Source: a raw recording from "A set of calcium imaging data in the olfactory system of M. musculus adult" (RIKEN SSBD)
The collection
In vivo two-photon calcium imaging (Olympus FV1000) of sensory neurons, their axon terminals in glomeruli, and mitral/tufted cells of adult mice, made to compare activity during nasal airflow and during odors at several dilutions.

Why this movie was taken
It is one odor trial, eugenol 1:1000 (dilution inferred from the file name), in a living, tracheotomized mouse with artificial sniffing, one cycle per 0.6 s (inferred). GCaMP3 reports calcium in mitral/tufted cells (dendrites in glomeruli, inferred). Both panels show the same 509 x 509 µm field, 1.99 µm per pixel. Left: gray fluorescence, fixed contrast. Right: dF/F against the mean of 48-53 s, blurred by 4 µm: black no change, red +30%, yellow +80%, white +150% or more, blue -25%, cyan -50%. The 88 frames, 0.429 s apart (3-frame running mean), cover 39.9 to 77.3 s of an 81 s recording. Stimulus times are not recorded; onset near 55 s is inferred from sampled trials of this series, and the offset is unknown. Motion and bleaching are not corrected and detector offset is not subtracted. Single sniffs cannot be resolved; fast flicker or banding may be aliasing.

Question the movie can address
Does fluorescence change during the trial, and if so where, when and in which direction?

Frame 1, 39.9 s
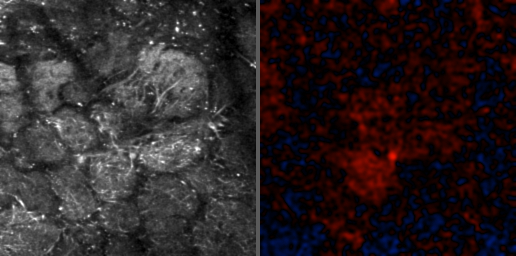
This is the glomerular layer of a living mouse's olfactory bulb, where smell first passes from nose to brain. Sensory neurons sharing one odorant receptor type send their axons into the same few glomeruli and release glutamate onto mitral and tufted cell dendrites. Local interneurons trim that drive, so odors emerge as patterns of excited and suppressed glomeruli. GCaMP3 fills the mitral/tufted dendrites, which form rounded tufts mostly 65 to 140 µm across; thick dendritic branches fan into the largest, about 150 µm wide and perhaps more than one glomerulus, and dim gaps separate neighbours. Calcium enters these dendrites through glutamate receptors and voltage-gated channels, so fluorescence follows their activity with a lag. The experiment will ask which glomeruli eugenol recruits or silences on top of the drive from artificial sniffing, since airflow alone activates sensory axons in about half of all glomeruli in other work [PMC13116878].

Odor has probably not yet arrived, and most glomeruli lie near their later reference level, with only noise-like speckle. One central glomerulus sits about 10% above it, together with a compact bright body at its border, perhaps an external tufted cell sending its tuft there. Their shared elevation suggests ongoing spontaneous or airflow-driven activity, although one frame cannot exclude slow drift or tissue movement.

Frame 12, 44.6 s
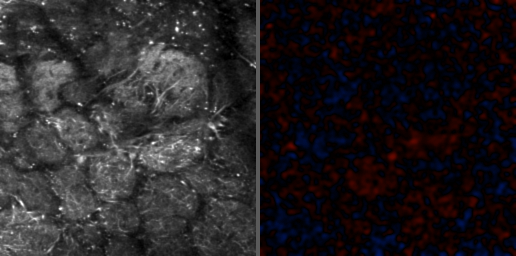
The bulb is still idling: mitral and tufted dendrites fluctuate weakly around their reference calcium level, and no glomerulus shows a sustained response. The central glomerulus loses most of its initial excess within about 1.5 s, then wavers by a few percent, so its elevation was a passing fluctuation rather than slow drift alone. The elongated bright neighbour rises and falls nearly in step with it, with small peaks near 40.3, 42.0, 43.3 and 44.6 s, and both lower corners tend to follow. The large dim tuft beneath the elongated one behaves differently, dipping slightly near 41.6 s. Wavering that picks out some glomeruli and skips others is what one expects if only certain receptor channels carry a common airflow drive, here seen through slow, aliased sampling. Tissue movement is an unlikely source, because the field hardly shifts.

The compact bright body stays elevated after the glomerulus fades, though it weakens too. This loosens the link I proposed. If it is a soma, its calcium could simply clear more slowly than in thin dendrites, or it may belong to another circuit element.

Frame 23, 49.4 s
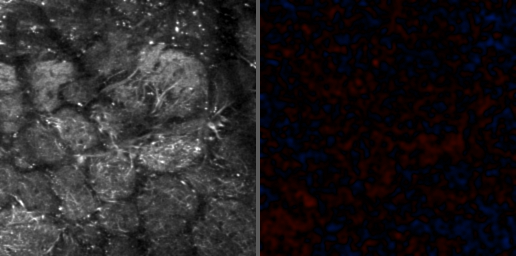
The bulb remains in its pre-odor state, with mitral and tufted dendrites making only small, brief excursions around resting calcium. The central and elongated glomeruli rise together by about 4 to 5% near 45.1 and 46.3 s, then dip together by as much at 47.2 s. Because the rises and the dip follow these glomeruli and not the field as a whole, shared airflow drive or local coupling is likelier than a tissue shift. At the lower left, a glomerulus dips near 47.6 s and now sits slightly above reference, again with no lasting response. The quieter map partly reflects that this moment falls inside the reference window.

The compact body stays elevated until about 46.8 s, then no longer stands out. Having lasted some seven seconds, its excess is too long for slow clearance of one brief calcium transient, which I suggested earlier; continued firing that then stopped, or slow drift in focus, is more likely.

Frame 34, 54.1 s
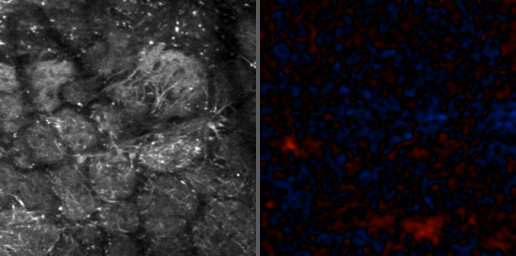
Two small sites are breaking away from the idling pattern, perhaps the first sign of recruitment. Calcium rises to about 10% above reference in the lower part of a large, dim glomerulus near the lower edge of the field and to about 15% at a compact, star-shaped spot within a dim glomerulus on the left. Both areas were already faintly up at 53.2 s and exceed the surrounding flicker by 54.1 s. With odor onset only estimated near 55 s, this could be early eugenol drive or a spontaneous burst; persistence will decide. The spot may be a single juxtaglomerular cell or local dendrites rather than a whole tuft.

Before that, the elongated bright glomerulus near the centre and its round neighbour alternate weakly, up at 49.4, 51.1 and 52.4 s and down between. That spacing, about 1.5 s, is what 0.6 s sniffs would give when aliased at this frame rate, so airflow-locked drive is plausible. Sniff-linked movement would alias identically, but the field barely moves and many tufts, including the large one nearby, lack the beat.

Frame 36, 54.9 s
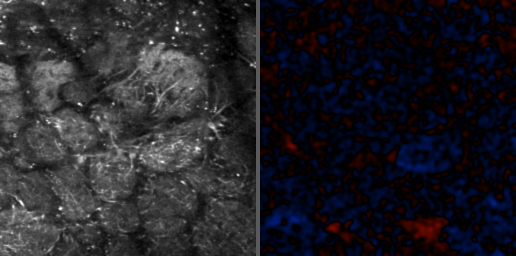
One small dendritic site near the lower edge is now holding its calcium rise while the rest of the bulb still idles. The lower site has stayed near 10% above reference since 53.7 s, longer than the three-frame averaging alone would explain, and its patch now ends in a fairly straight upper border. It may therefore be a separate small glomerulus rather than part of the large dim one, as I wrote. A second small site to its left appears at 54.5 s and strengthens. The star-shaped spot is fading, so it looks more like a passing burst.

The elongated bright glomerulus falls about 4% below reference almost throughout its outline, and the lower-left one dips too. Dips of this size came and went with the sniff-like waver before, so a trough in airflow drive is the simplest reading; nothing yet shows inhibition from newly active neighbours. Onset of the eugenol response is possible but unproven.

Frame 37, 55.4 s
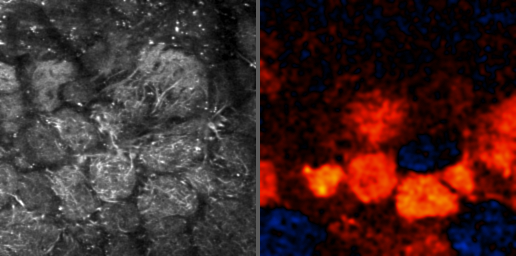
Mitral and tufted cells have abruptly entered a strong, glomerulus-specific response, best explained by eugenol reaching the nose. Within one frame step, calcium climbs roughly 35 to 50% above reference in the round central glomerulus, the large one beneath the elongated glomerulus, its small neighbour and a compact patch to the left, and 20 to 30% in glomeruli at the left and right edges. A dark gap still separates the large and small tufts, as expected if separate receptor channels drive each. Because of the running mean, the true step is probably steeper. Weaker signal above the round glomerulus looks fan-like, perhaps dendrites partly outside the focal plane.

The elongated glomerulus stays slightly below reference beside strongly active neighbours, and both lower corners fall to about 5% below. Interneuron-mediated inhibition or lost airflow drive could explain this, though such dips are still no larger than the earlier waver.

The earlier lower site holds near 10 to 12% without joining the surge, while a separate tuft just below it, at the lower edge, rises with the others to about 18%. The site's activity was therefore probably spontaneous rather than early eugenol drive.

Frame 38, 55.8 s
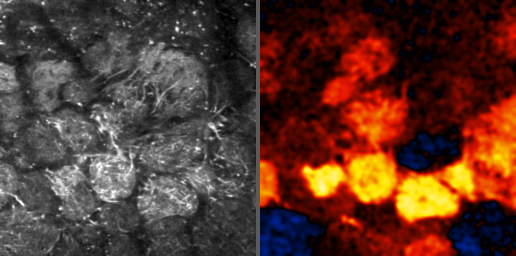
The eugenol response is spreading to more glomeruli. In the first-recruited tufts calcium stands roughly 75 to 95% above reference, enough that they visibly brighten in raw fluorescence; since each frame averages three, this second equal rise is what one abrupt step would give and need not mean growing drive. Two dim glomeruli beside the large upper tuft, near reference a frame ago, now rise about 30%, while that large tuft barely changes. Their later, weaker start probably reflects lower-affinity receptors or slower build-up of drive. The lag, about 0.4 s, is shorter than one sniff, so the frames cannot tell a later sniff phase from a second sniff.

The fan-like signal now narrows into a stalk that meets the round central glomerulus. It may therefore be dendrites of that glomerulus's own mitral/tufted cells, sharing its excitation, rather than another tuft.

The elongated glomerulus and both lower corners stay below reference without deepening clearly as their neighbours intensify. If interneurons impose this suppression, it does not simply scale with neighbouring excitation; lost airflow drive remains possible.

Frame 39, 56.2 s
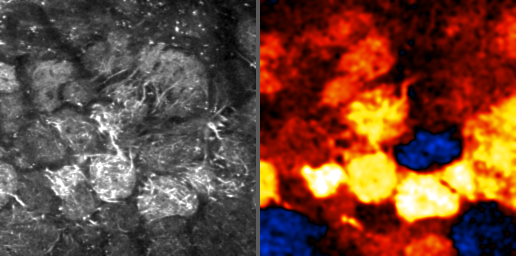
Eugenol-driven glomeruli are now on different schedules. The large tuft beneath the elongated glomerulus and the compact left patch reach about 125 to 135% above reference, completing the ramp that averaging makes of one abrupt step, whereas the round central glomerulus gains only about half as much; its input may already be weakening, or inhibition may be limiting it. The region at the right edge climbs steeply and still builds, while the two dim upper glomeruli gain only modestly.

The fan-like dendrites roughly double their response to about 75%, approaching the round glomerulus, and the trunk joining them visibly brightens in raw fluorescence. This supports a shared cell population, with spikes perhaps spreading calcium along the branches, although the fan's later rise and glomerulus-like size still allow a separately driven tuft.

The elongated glomerulus now falls clearly, to roughly 10% below reference overall and 15% in its core. This weakens my remark that suppression was not deepening. Growing lateral inhibition could do it, but in other mice calcium suppression in mitral/tufted dendrites nearly always came with reduced glutamate input [PMC8059884], which would fit lost airflow drive.

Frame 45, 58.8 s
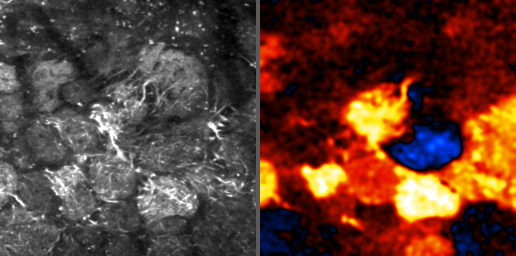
Eugenol excitation is splitting into transient and sustained responses. Mitral/tufted dendrites of the round central glomerulus hold until 56.7 s, then drop from roughly 90% to about 40% above reference by 58.0 s and fall more slowly afterwards. The two dim upper glomeruli mostly return toward reference by 57.5 s, and the small tuft beside the large one loses about half its signal. The large tuft and the fan stay strongly active, so odor removal alone is unlikely; receptor adaptation or interneuron feedback, differing between glomeruli, is more probable.

The fan peaks near 57.1 s and keeps its signal, including the trunk and a curved dendrite, as the round glomerulus fades. This weakens my claim that they share one cell population: the fan is probably a separately driven tuft whose trunk merely passes the round glomerulus's border.

Calcium in the elongated glomerulus falls further, to roughly 15% below reference overall and 25% in its core, while both lower corners return almost to reference. The elongated tuft's suppression is therefore its own, whereas the corners' dip was small enough to be partly sniff-linked waver.

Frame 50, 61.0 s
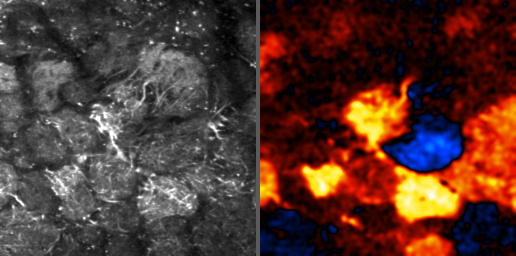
The mitral/tufted response has settled into a sustained phase that slowly runs down. Calcium in the large tuft slips from well over 100% to roughly 100% above reference, the right-edge region from about 65% to 45%, and the round central glomerulus from about 35% to 20%. The fan and compact left patch lose proportionally less. This gradual decline is slower than GCaMP3 usually clears calcium once firing stops, so input probably continues while sensory neurons adapt or presynaptic inhibition reduces their glutamate release. Odor may still be present.

Suppression does not run down with excitation: the elongated glomerulus still deepens slightly, to about 20% below reference overall and 25 to 30% in its core, within sharp borders. Either inhibition keeps building even as excitatory drive weakens, or this tuft has simply lost its tonic, perhaps airflow-driven, input. Bleaching alone would not spare its neighbours.

The lower corners stay within a few percent of reference, no further off than before odor, so they add little evidence about suppression.

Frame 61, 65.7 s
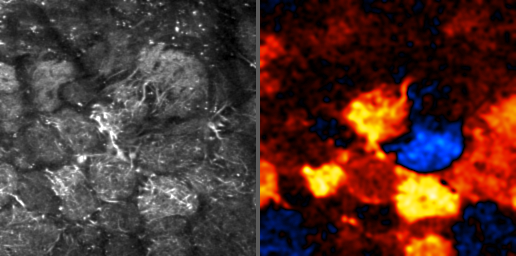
Mitral and tufted cells remain in the sustained phase some ten seconds after the response began, so eugenol is probably still driving them; stored calcium alone should have cleared by now. Run-down is uneven. The right-edge region slips from about 45% to 30-35% above reference and the large tuft, fan and left patch each lose about a tenth to a seventh, while the small lower-edge tuft moves the other way, growing from about 44% to 55%. Opposite trends fit receptor-specific adaptation and facilitation better than uniform bleaching; in other mice, glutamate input to mitral/tufted dendrites adapts in some glomeruli and builds over successive sniffs in others [PMC8059884].

The elongated glomerulus stays about 20% below reference, nearly 30% in its core, so its suppression has neither adapted nor rebounded.

Over this plateau, the lower corners nearly regain reference near 61.6 s, sink, then partly recover at 63.1 s, while the round glomerulus, large tuft, fan and left patch brighten slightly on the same 1.5 s beat. Aliased airflow drive is the likelier source, since the field barely moves. The corners' earlier dips may be the same waver.

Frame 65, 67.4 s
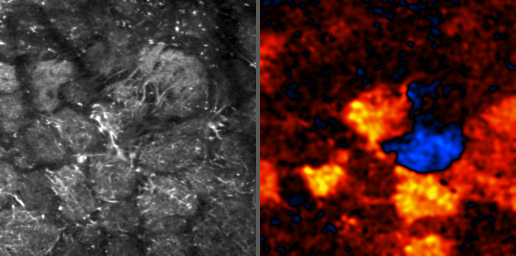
Eugenol drive is probably ending, about 12 s after the response began. Mitral/tufted cells hold their plateau until about 66.6 s and sag slightly at 67.0 s. Then, within one frame step, calcium in the large tuft drops from about 80% to 60% above reference, the round glomerulus falls to about 10%, and the fan and left patch decline too. A fall shared by separate receptor channels, and far faster than the preceding run-down, fits odor removal better than adaptation, which differed between glomeruli. The small lower-edge tuft alone keeps its level, near 50%.

Both lower corners rise in the same step from a few percent below reference to about 5% above, as if released from odor-driven suppression. In the earlier waver they rose together with the excited tufts; here they rise as those fall, so this is probably a different event, and a real odor-linked component looks likelier than I last suggested.

The elongated glomerulus stays roughly 20% below reference, so its inhibition or lost drive has not yet lifted. Continued decline would confirm odor offset.

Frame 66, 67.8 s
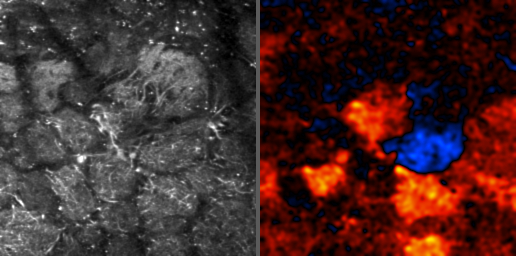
Mitral and tufted cells keep losing calcium, the continued decline expected if eugenol has left the nose. The large tuft drops from roughly 60% to just over 40% above reference, and the fan, left patch and right-edge region weaken too, while the round central glomerulus now lies near baseline. Calcium clearance, slow GCaMP3 unbinding and the running mean all stretch the fall, so these steps do not show exactly when firing stopped. The small lower-edge tuft barely fades, perhaps because its cells fire on or residual odor still drives a sensitive receptor.

The elongated glomerulus remains roughly 20% below reference, with no clear rebound. If inhibition holds it down, that inhibition outlasts the first part of its neighbours' decline; slow recovery of tonic, perhaps airflow-driven, input would look the same. Both lower corners now climb to about 10% above reference, beyond their pre-odor waver, so they overshoot rather than merely recover. Rebound from inhibition or returning airflow drive could produce this.

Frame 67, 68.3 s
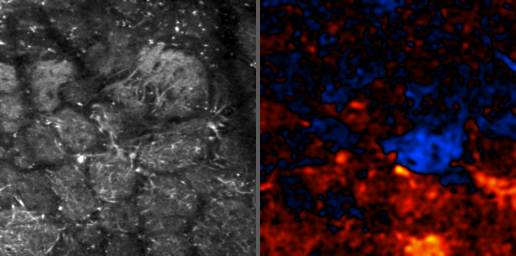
Mitral and tufted cells lose most of their remaining eugenol signal in this step, which strengthens the case for odor offset. Calcium in the large tuft drops from just over 40% to about 17% above reference, the fan and left patch fall to about 5 and 11%, and the upper right-edge region reaches baseline.

The small lower-edge tuft stays near 45 to 50%, and a strip in the lower right-edge region near 25%, probably through prolonged firing or lingering drive to sensitive receptors. Two compact spots, at the large tuft's corner and near the left patch, also outlast the dendritic signal, having risen slowly during the odor and held about 70% and 40% since before its collapse. They coincide with bright bodies in raw fluorescence and may be juxtaglomerular cells that fire on.

The lower corners hold their overshoot of about 10%. The elongated glomerulus remains about 16% below reference, at most beginning to recover. Its suppression therefore outlasts most of its neighbours' excitation, so any inhibition is not simply tracking their current activity.

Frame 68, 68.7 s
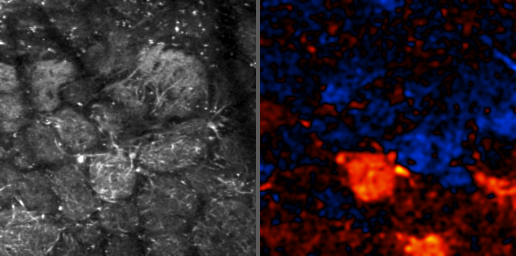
The round central glomerulus abruptly re-excites as the rest of the eugenol response dies away. Its mitral/tufted dendrites jump from near baseline to roughly 35% above reference in one step, visibly brightening in raw fluorescence. The rise fills the whole tuft and stops at its border, so its cells probably fired together; external tufted bursts, gap junctions and glutamate spillover are possible synchronizers. Two sister trials show the same jump within a second of this moment, so it is locked to the end of the odor rather than a chance spontaneous burst. Post-odor rebound from inhibition or returning airflow drive could trigger it; true off-responses are rare, about 2% of responding glomerular regions in another study [PMC3578271]. Movement would not spare its neighbours.

The large tuft falls further, to about 6%, and the fan slips slightly below reference, so this is not renewed odor drive everywhere. The lower-edge tuft still persists.

The elongated glomerulus weakens its suppression to roughly 11% below reference, a first real sign of recovery. The spot I placed near the left patch sits at the round glomerulus's corner and may belong to its circuit, although it was active before this burst.

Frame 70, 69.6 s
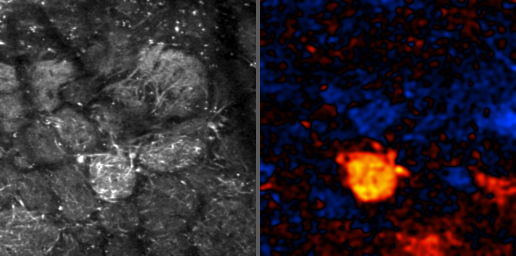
The round glomerulus turns its re-excitation into a sustained burst as the elongated neighbour escapes suppression. Calcium in the round tuft climbs from about 35% to 57% above reference by 69.1 s, then nearly levels off at 60%; the running mean may stretch a sharper rise. Small bodies at its upper corners, and a process along its upper edge, stay raised too. They are probably juxtaglomerular cells and dendrites of the same network, such as external tufted cells, which can drive bursts in other preparations.

Most of the elongated glomerulus returns to reference by 69.1 s and stays there without overshoot. These two tufts wavered together before odor, so returning airflow drive or shared release from inhibition could explain both. The lower corners, which shared that waver, have lost their overshoot and settle at about reference.

Elsewhere the eugenol response keeps fading: the lower-edge tuft falls to about 25%, so its prolonged activity is ending, and the fan, the upper right-edge region and the small neighbour of the large tuft lie about 6 to 10% below reference, perhaps after-inhibition.

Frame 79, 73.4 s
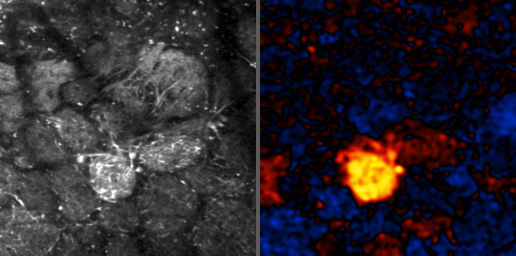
The round glomerulus holds its post-odor burst for more than four seconds, too long for one transient's decay, so its cells probably keep firing. Calcium in its tuft reaches about 70% above reference by 70.4 s, then wavers between 64 and 75% without a clear trend, on the same 1.5 s beat as before odor, so sniffing still modulates it. Returning airflow drive, recurrent excitation within the tuft, or both could sustain it.

The elongated neighbour now overshoots as well, rising to about 8% above reference by 70.4 s and wavering from 3 to 10% in step with the round tuft, far more weakly. Shared airflow input remains plausible, perhaps with rebound from inhibition.

The lower-edge tuft loses its last eugenol signal by about 71.5 s and then sinks about 5% below reference. Only the separate site just above it, active since before odor, stays faintly raised. The fan, the upper right-edge region and the small neighbour of the large tuft stay below reference too, so after-suppression outlasts odor drive by seconds. The left-edge glomerulus rises gradually to about 15% while the lower left corner sinks, so activity is redistributing rather than simply returning to baseline.

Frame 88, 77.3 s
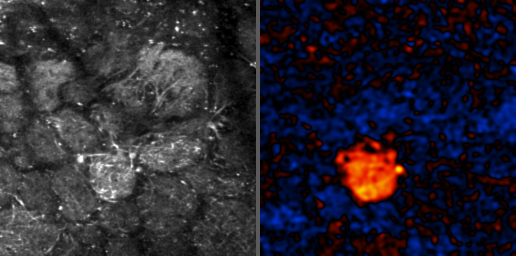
The round glomerulus still holds its post-odor burst more than eight seconds after it began, though it dips sharply at the end. Calcium in its tuft wavers between about 60 and 74% above reference on the 1.5 s sniff-like beat, then falls to 61% at 76.9 s and 45% in the final step. That last fall coincides with an expected trough of the beat but goes deeper, so its cells may be starting to reduce firing together, or one sniff may have driven them less. The compact body at its right border holds near 65% as the tuft dips, which suggests it fires independently of the tuft's waver.

The elongated neighbour and left-edge glomerulus waver, then also return to about reference in that last step, so loss of shared airflow drive is possible, though a small focus shift could contribute. The lower-edge tuft stays 5 to 8% below reference, and the site above it, raised since before odor, falls abruptly silent at 74.3 s. After-suppression lifts in the small neighbour of the large tuft but hardly eases in the fan and upper right-edge region. Much of the bulb is near its pre-odor state, but whether the burst ends lies beyond this clip.

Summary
In the olfactory bulb, each glomerulus gathers axons of sensory neurons sharing one receptor, and mitral/tufted dendrites read out their glutamate while interneurons adjust it. From 39.9 to 54.9 s these dendrites showed only weak calcium changes; the round, elongated and lower-corner glomeruli wavered on a 1.5 s beat, as aliased 0.6 s sniffs would. At 55.4 s several tufts rose together, best explained by eugenol arriving; others joined by 56.2 s, and the strongest exceeded 100% above reference. The elongated glomerulus was slowly suppressed to about 20% below reference, nearly 30% in its core. By 58 s the round central glomerulus had lost about half its response, while the large tuft, fan and left patch sustained theirs with slow run-down. Most excitation collapsed between 67.0 and 68.7 s, probably at odor offset. The elongated glomerulus recovered by 69.1 s, then slightly overshot. The round one re-excited at 68.7 s and held a burst for more than eight seconds, wavering and dipping to about 45% above reference at 77.3 s.

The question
Yes: fluorescence changes clearly, in both directions and in glomerulus-specific places. Increases begin at 55.4 s and fill the large tuft, fan, left patch, both edge regions and, transiently, the round glomerulus; the 61.0 s frame shows the sustained pattern. The elongated glomerulus decreases most; the lower corners dip only weakly and overshoot by about 10% near 68 s. Frames from 67.4 to 68.7 s show excitation ending, and 68.7 to 77.3 s show the late burst. The movie answers where, when and in which direction clearly. Two sister trials repeat the same onset, pattern, collapse and late burst to within about a second, so the response is locked to the trial. Eugenol as the cause is still inferred, because stimulus times are unrecorded and no blank trial was compared. Unsubtracted detector offset makes the percentages underestimates.

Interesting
1. The round glomerulus bursts just after the odor response ends, in this and both sister trials, which makes a chance burst unlikely. It could rebound from inhibition or regain airflow drive that eugenol had masked; it shared the sniff-like beat before odor. Two compact bodies at its borders were active from early in the odor, so they do not mark the start of the burst. Stopping airflow at odor offset and silencing local cells would test this.

2. The elongated glomerulus wavers with the round one before odor, deepens its suppression over about six seconds, and stays down until most neighbours have fallen. This could be slow lateral inhibition or lost tonic airflow input; in other mice such suppression usually came with reduced glutamate input [PMC8059884], which favours lost drive. The suppression is clear, its mechanism unknown here. Stopping airflow, blocking GABA-B and GABA-A receptors, and imaging its sensory terminals would separate these.

3. The small lower-edge tuft grows from about 40% to 55% while others run down, hardly falls when they collapse, and fades only by about 71.5 s before sinking below reference. It may receive a sensitive or facilitating input. It is distinct from a site just above it that was active from 53.2 s, before odor, until 74.3 s. I am confident of the slow decay, less of its cause. Blank trials, an odor sensor and a dilution series would help.

